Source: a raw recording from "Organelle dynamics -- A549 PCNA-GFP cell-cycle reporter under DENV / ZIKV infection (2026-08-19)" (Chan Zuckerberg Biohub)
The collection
Live A549 human lung adenocarcinoma cells, endogenously tagged with PCNA-GFP, were filmed uninfected (well B2), with dengue virus (B3) or with Zika virus (B4), 25 fields per condition, to follow a cell-cycle reporter during infection. Both viruses were used at MOI 5; 70,000 cells were seeded per well. Imaging was on the mantis label-free and light-sheet microscope.

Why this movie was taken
It is one field of the Zika well, not selected for what it shows. Left panel: PCNA fluorescence (white), a reporter of DNA replication foci in S phase. Right panel: label-free phase of the same field, one plane. 67 frames, 30 min apart, from 5 to 38 h after infection; virus was added before filming began. 0.227 µm per pixel in the full-size movie. Limits: no channel reports which cells are infected. The fluorescence is a projection that may not span the cells' whole depth, reduced in size, with gamma 0.55 and fixed contrast; the brightest parts can saturate. Bleaching, drift and focus are not corrected. Fields of one well may overlap, so they are not independent replicates.

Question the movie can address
How do PCNA signal and pattern, cell division, and cell shape and number behave over time in a Zika-exposed culture, and do they differ from the uninfected and dengue wells?

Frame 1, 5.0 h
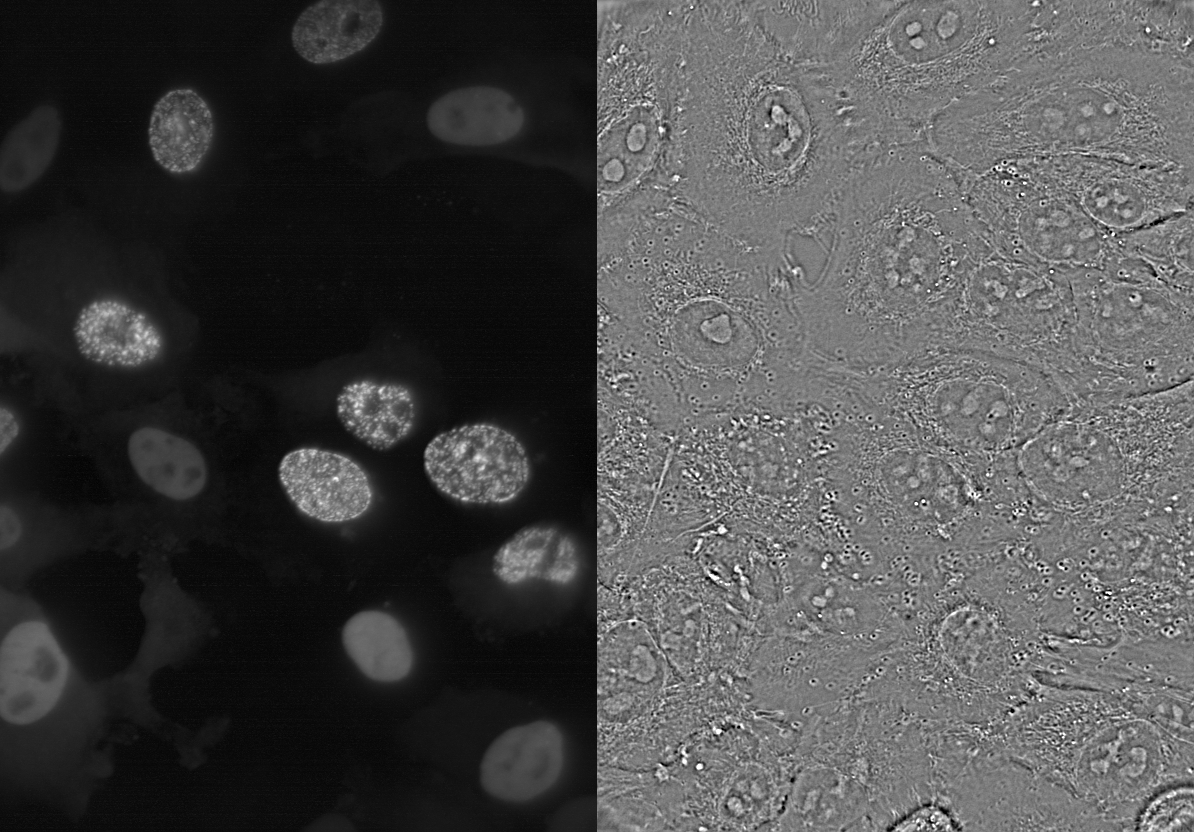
These are A549 lung epithelial cells spread in a nearly continuous sheet, each carrying its replication machinery in a nucleus with prominent nucleoli. PCNA is the sliding clamp that tethers DNA polymerases to the template. In G1 and G2 it is spread through the nucleoplasm, and in S phase it gathers at replication sites, finely dispersed at first and then in coarser or peripheral clusters as later-replicating chromatin is copied. Zika is an RNA virus that replicates on ER membranes in the cytoplasm, so any effect on these nuclei would be indirect, through host signalling, stress or lost resources. The movie can test whether S phase, division and survival change, but not which cells are infected.

At 5 h the culture is actively cycling. Roughly half of the labelled nuclei are in S phase: several contain dense, fine foci, and others have coarser spots, some along the nuclear rim, probably mid S. The rest hold PCNA evenly, excluded only from nucleoli, as in G1 or G2, which one frame cannot separate. Several nuclei in phase have no clear PCNA signal, so probably not every cell carries or expresses the tag. Most cells are flat with intact nuclei. Two rounded cells at the field's edge could be mitotic or detaching. No widespread cytopathic effect is evident, as expected this early.

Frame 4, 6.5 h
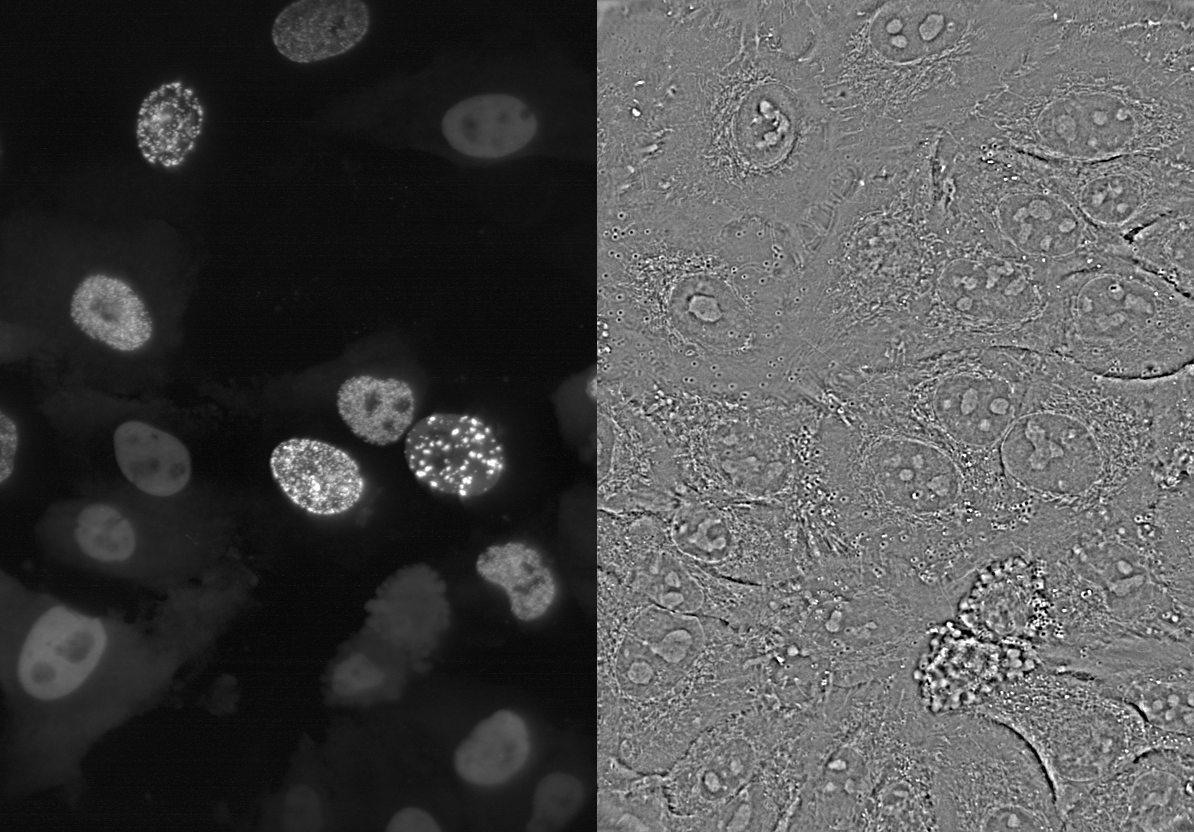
One cell has gone through mitosis, while its neighbours keep copying DNA. At 5 h its nucleus held even PCNA with no nucleolar gaps, fitting late G2 or prophase. By 5.5 h it had rounded up and PCNA filled the whole cell, so the nuclear envelope had broken down. By 6 h it was two blebbing bodies, and at 6.5 h PCNA is gathering again in at least one, as a daughter nucleus re-forms and imports it. Blebbing could suggest apoptosis, but this order fits cytokinesis, when cortical tension commonly drives blebs; respreading would confirm it.

S phase moves on too. The large nucleus right of centre has gone from dense foci to fewer, bigger ones, as late-replicating chromatin takes over, and the small upper-left nucleus is coarsening. Two nuclei I called probably mid S have instead become finer and more uniform, so they may be in early S, though focus could contribute. Replication and division therefore continue in this virus-exposed field.

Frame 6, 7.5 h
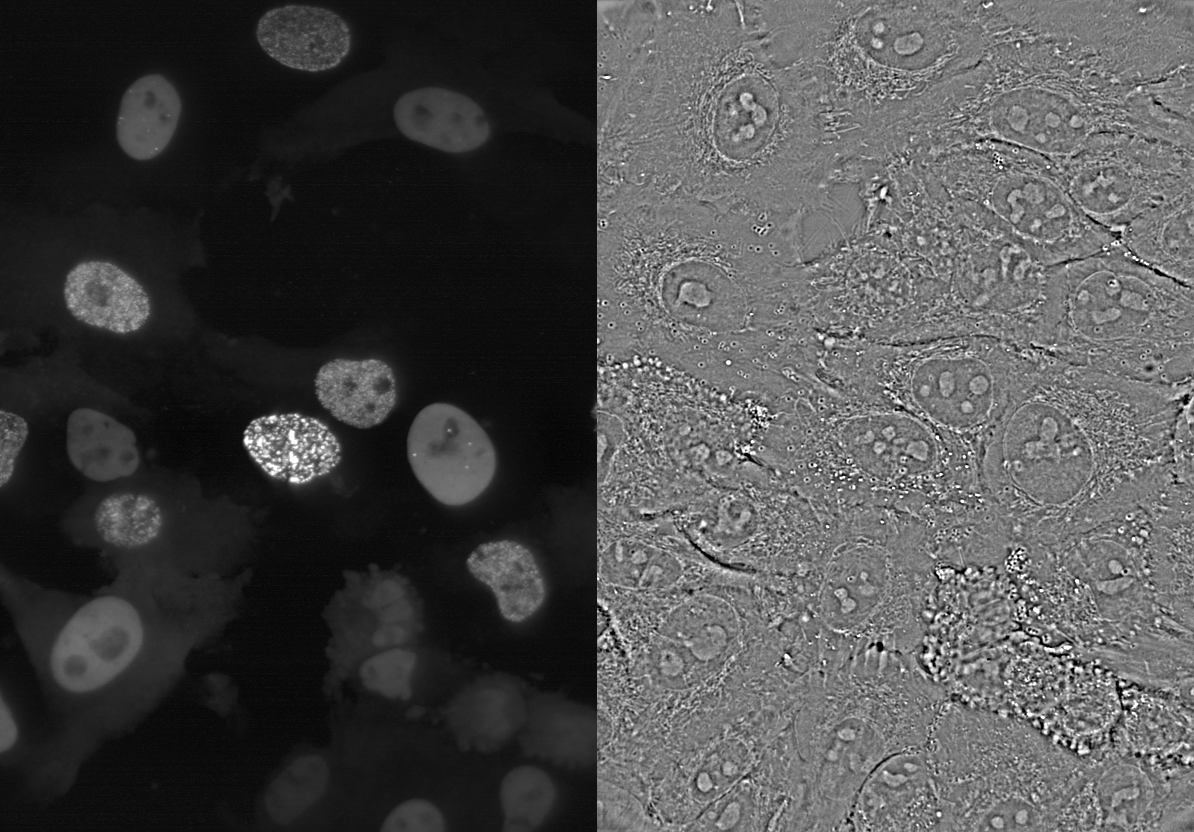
Cells are crossing both boundaries of S phase. The large nucleus right of centre lost its big foci by 7 h, and the upper-left nucleus followed by 7.5 h. Both now hold even PCNA with only a few residual dots, so the clamps have probably been unloaded as late replication finished and these cells entered G2. The small nucleus at left did the reverse, going from even PCNA at 6.5 h to faint foci and then distinct ones. It was therefore in G1, and PCNA is now loading at replication sites. The central nucleus coarsens as it advances through S.

A second tagged cell, at lower right, rounded up by 7 h with PCNA released throughout it, and by 7.5 h blebbing bodies stand in its place, probably two daughters. Above the central cells, a cell without detectable PCNA-GFP rounded on retraction fibres at 7 h and had flattened again by 7.5 h, so untagged cells are dividing too. The earlier pair is flattening and PCNA has accumulated in both daughters' nuclei, which supports cytokinesis over apoptosis, although one nucleus looks lobed. Zika exposure has not visibly halted cycling here.

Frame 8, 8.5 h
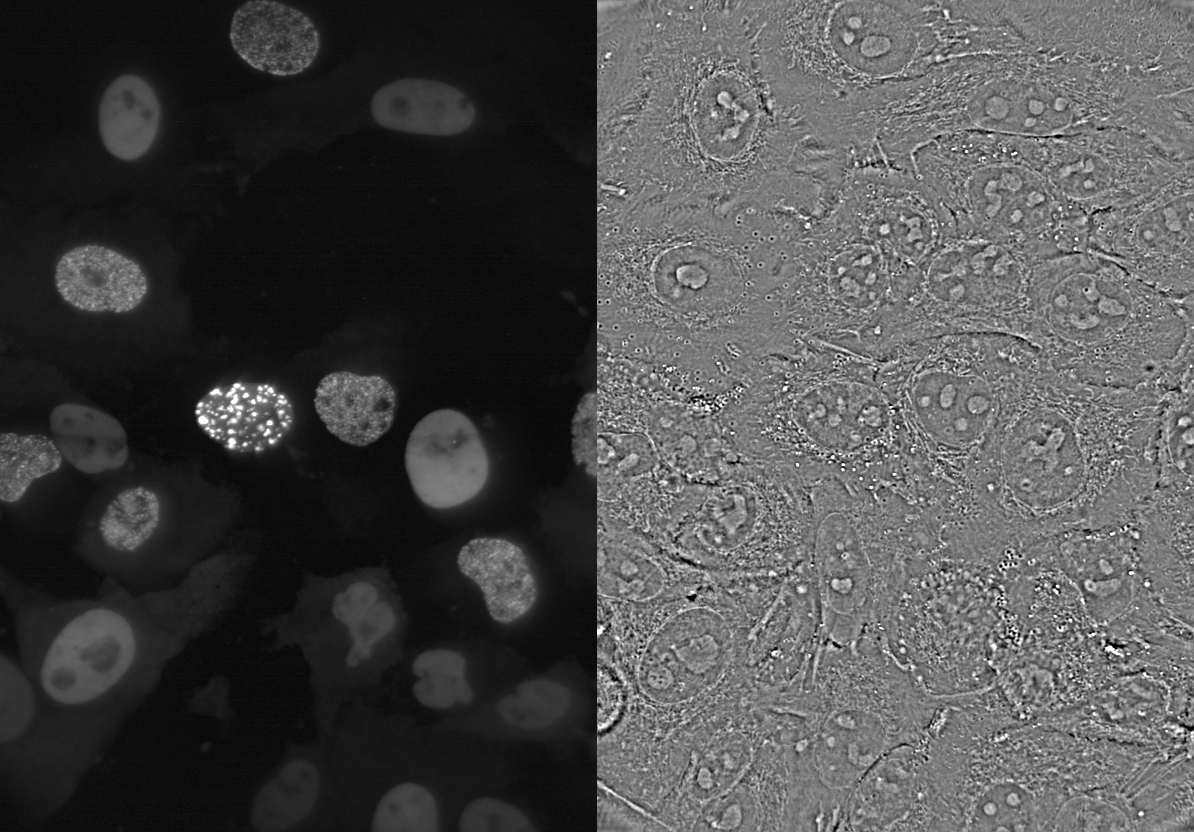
The central cell has entered late S phase. Its crowded PCNA clusters have resolved, first at 8 h and more clearly by 8.5 h, into fewer, larger, well-separated foci across the nucleus and at its rim, with little PCNA between them. Most clamps are probably now concentrated on late-replicating heterochromatin. The small left nucleus is also advancing, its foci sharper and more clustered. The two nuclei I placed in probable G2 have lost their residual dots, which supports completed replication.

The recently divided cells continue to flatten, with PCNA inside nuclei and no replication foci, consistent with early G1. One nucleus remains multilobed and another is notched; newly re-formed nuclei can be irregular, but persistent lobing would suggest faulty chromosome segregation, which a single Zika-well field cannot attribute to virus.

Above the central cells, two small neighbouring nuclei without detectable PCNA-GFP became distinct by 8 h where the untagged cell had rounded at 7 h. They are therefore most likely its two daughters, with envelopes and nucleoli already rebuilt within about an hour of mitosis.

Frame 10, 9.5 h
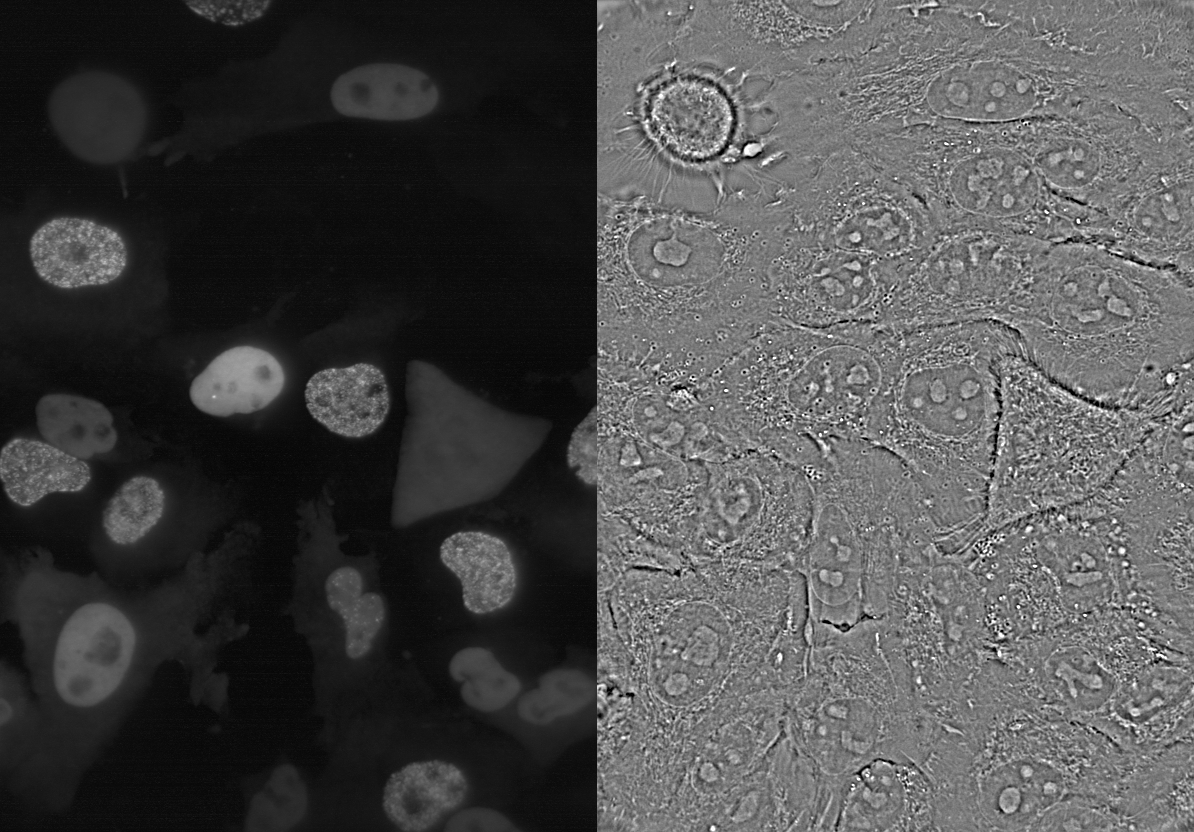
Two cells have left G2 and entered mitosis, apparently the pair that finished replication at 7 to 7.5 h, which supports that assignment and puts G2 at roughly 2 to 2.5 h. In the upper-left cell, the nucleolar gaps in PCNA had nearly gone by 9 h, as nucleoli disassembled and the cell body pulled in around a still-intact nucleus. By 9.5 h it is a sphere held by retraction fibres, with PCNA diluted throughout. The large cell right of centre has also released its PCNA, so its envelope has broken down, but it is still triangular, probably because its corners remain anchored.

The central cell finished S phase abruptly: its large foci were nearly gone by 9 h, leaving even PCNA and a last dot or so, consistent with early G2. A nucleus at the lower edge gained foci, entering S.

The small left nucleus now looks finer, so its earlier clustering may not have marked progress. The lobed daughter nucleus remains lobed.

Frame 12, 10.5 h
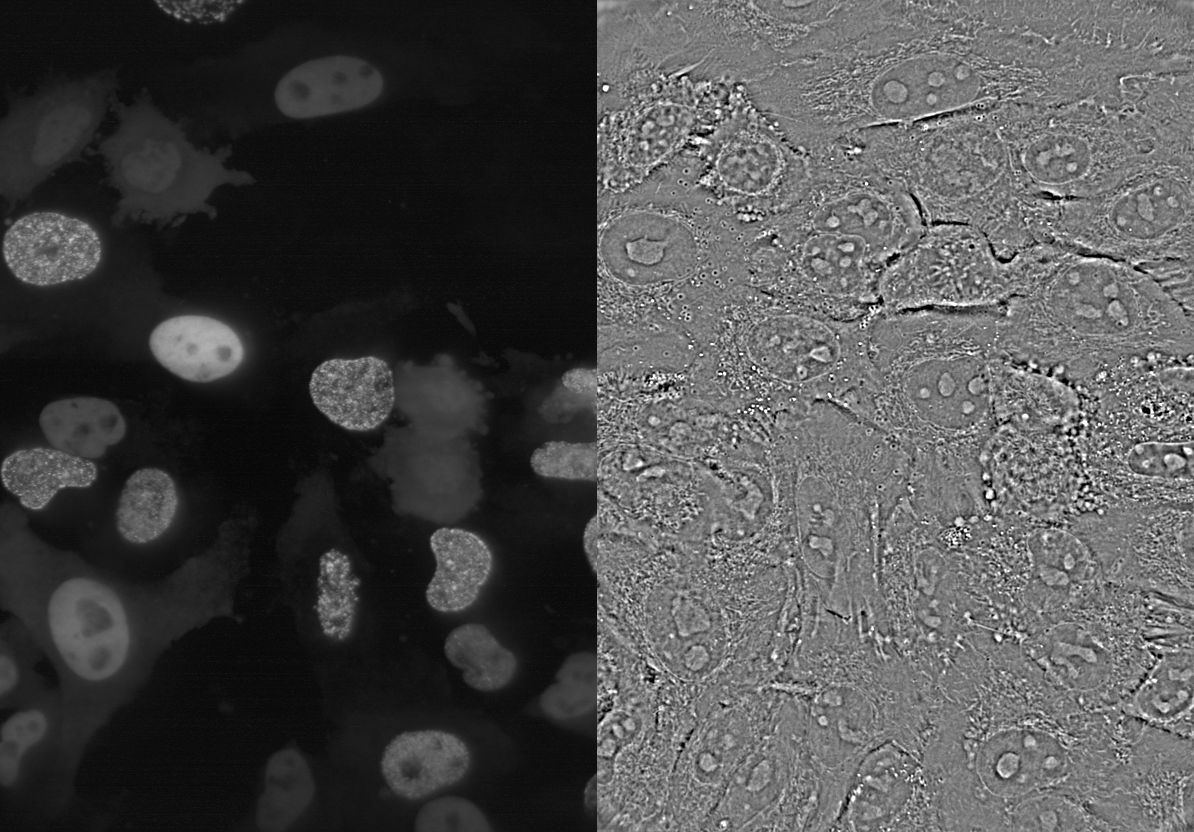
Both mitotic cells have now divided, which confirms that Zika exposure has not blocked these G2 cells from finishing mitosis. The upper-left sphere had become two blebbing daughters by 10 h. By 10.5 h they are spreading, and faintly brighter PCNA in each nucleus shows that envelopes have re-formed and import has begun. The triangular cell shortened into a block by 10 h, with two parallel PCNA-poor bars near its ends, probably separated anaphase chromosomes excluding the free clamp. By 10.5 h it has split into two lobes, with PCNA still diffuse.

The lobed nucleus switched within 30 min from even PCNA with faint dots to bright, coarse foci, and it has narrowed. It may have entered S phase despite its shape, but foci this coarse at onset could also reflect DNA repair or chromatin stress.

The central nucleus has lost its last dot, supporting G2. Above it, a cell without detectable PCNA has contracted and lost its visible nucleoli, probably entering mitosis.

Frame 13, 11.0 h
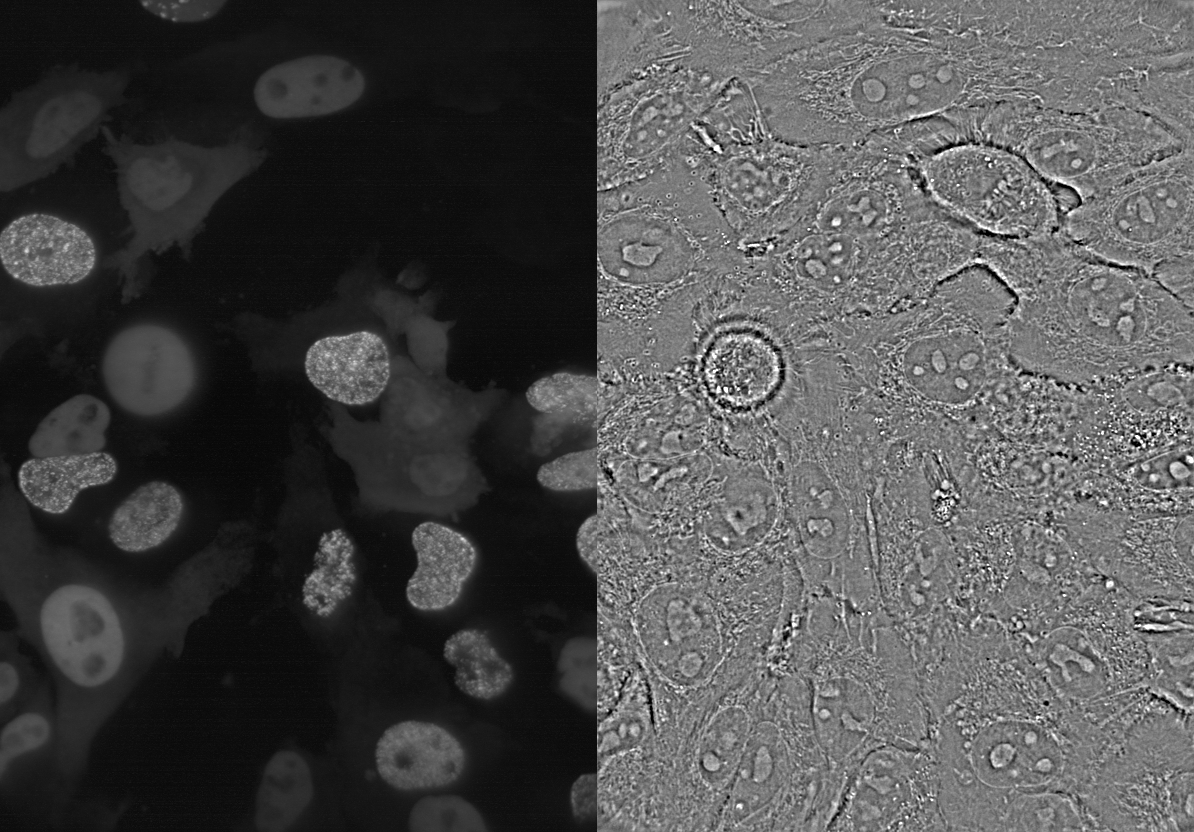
The central cell has ended G2 and reached mitosis. At 10.5 h its nucleus was intact, with nucleolar gaps in even PCNA; now it is a sphere with PCNA released throughout and a faint PCNA-poor bar across its middle, probably the metaphase plate. Its late-S foci faded near 9 h, giving a G2 of about 1.5 to 2 h.

The triangular cell's lobes have flattened and PCNA has begun accumulating in two re-formed nuclei. No clear boundary separates their cytoplasm, so they may overlap, or cytokinesis may be incomplete. The upper-left daughters keep spreading.

The notched nucleus has switched from nearly even PCNA to distinct foci, an hour after the lobed one did. If they are sisters from the division at about 6 h, this near-synchrony favours S-phase entry after about 4 to 5 h of G1 over isolated damage, though stress shared from one faulty mitosis remains possible.

A cell without detectable PCNA is rounded with retraction fibres. It stands where an intact nucleus lay just above the cell that contracted at 10.5 h, whose own site has already cleared and flattened, so it is probably a second untagged mitosis.

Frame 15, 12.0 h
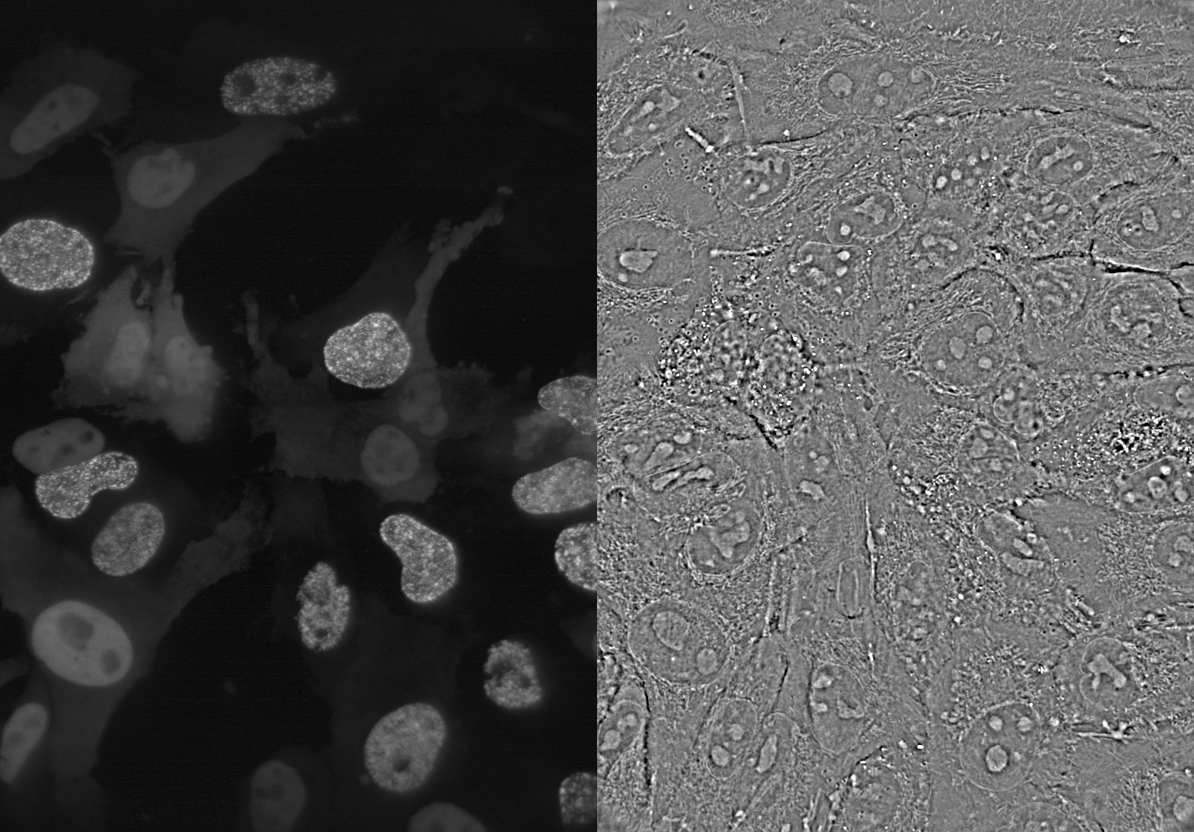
The central cell has completed mitosis within half an hour of metaphase. By 11.5 h it was two blebbing daughters, and by 12 h they are flattening side by side with PCNA accumulating in a nucleus in each, as new envelopes resume import. Two neighbouring cells without detectable PCNA, one contracted at 10.5 h and one rounded at 11 h, have also flattened, and about four small nuclei now lie where two stood before, so both probably divided.

The uppermost cell has begun S phase: its even PCNA showed faint foci at 11.5 h and distinct ones by 12 h, placing it in G1 before.

The lobed and notched nuclei keep their foci, now somewhat finer in the lobed one as it widens. This sustained pattern favours replication, though it does not exclude replication stress.

The triangular cell's lower daughter is concentrating PCNA in a smooth nucleus, but its upper daughter's nucleus looks multilobed, possibly from imperfect chromosome segregation. A549 cells are aneuploid, so this need not be viral. Whether their cytoplasm has separated remains unclear.

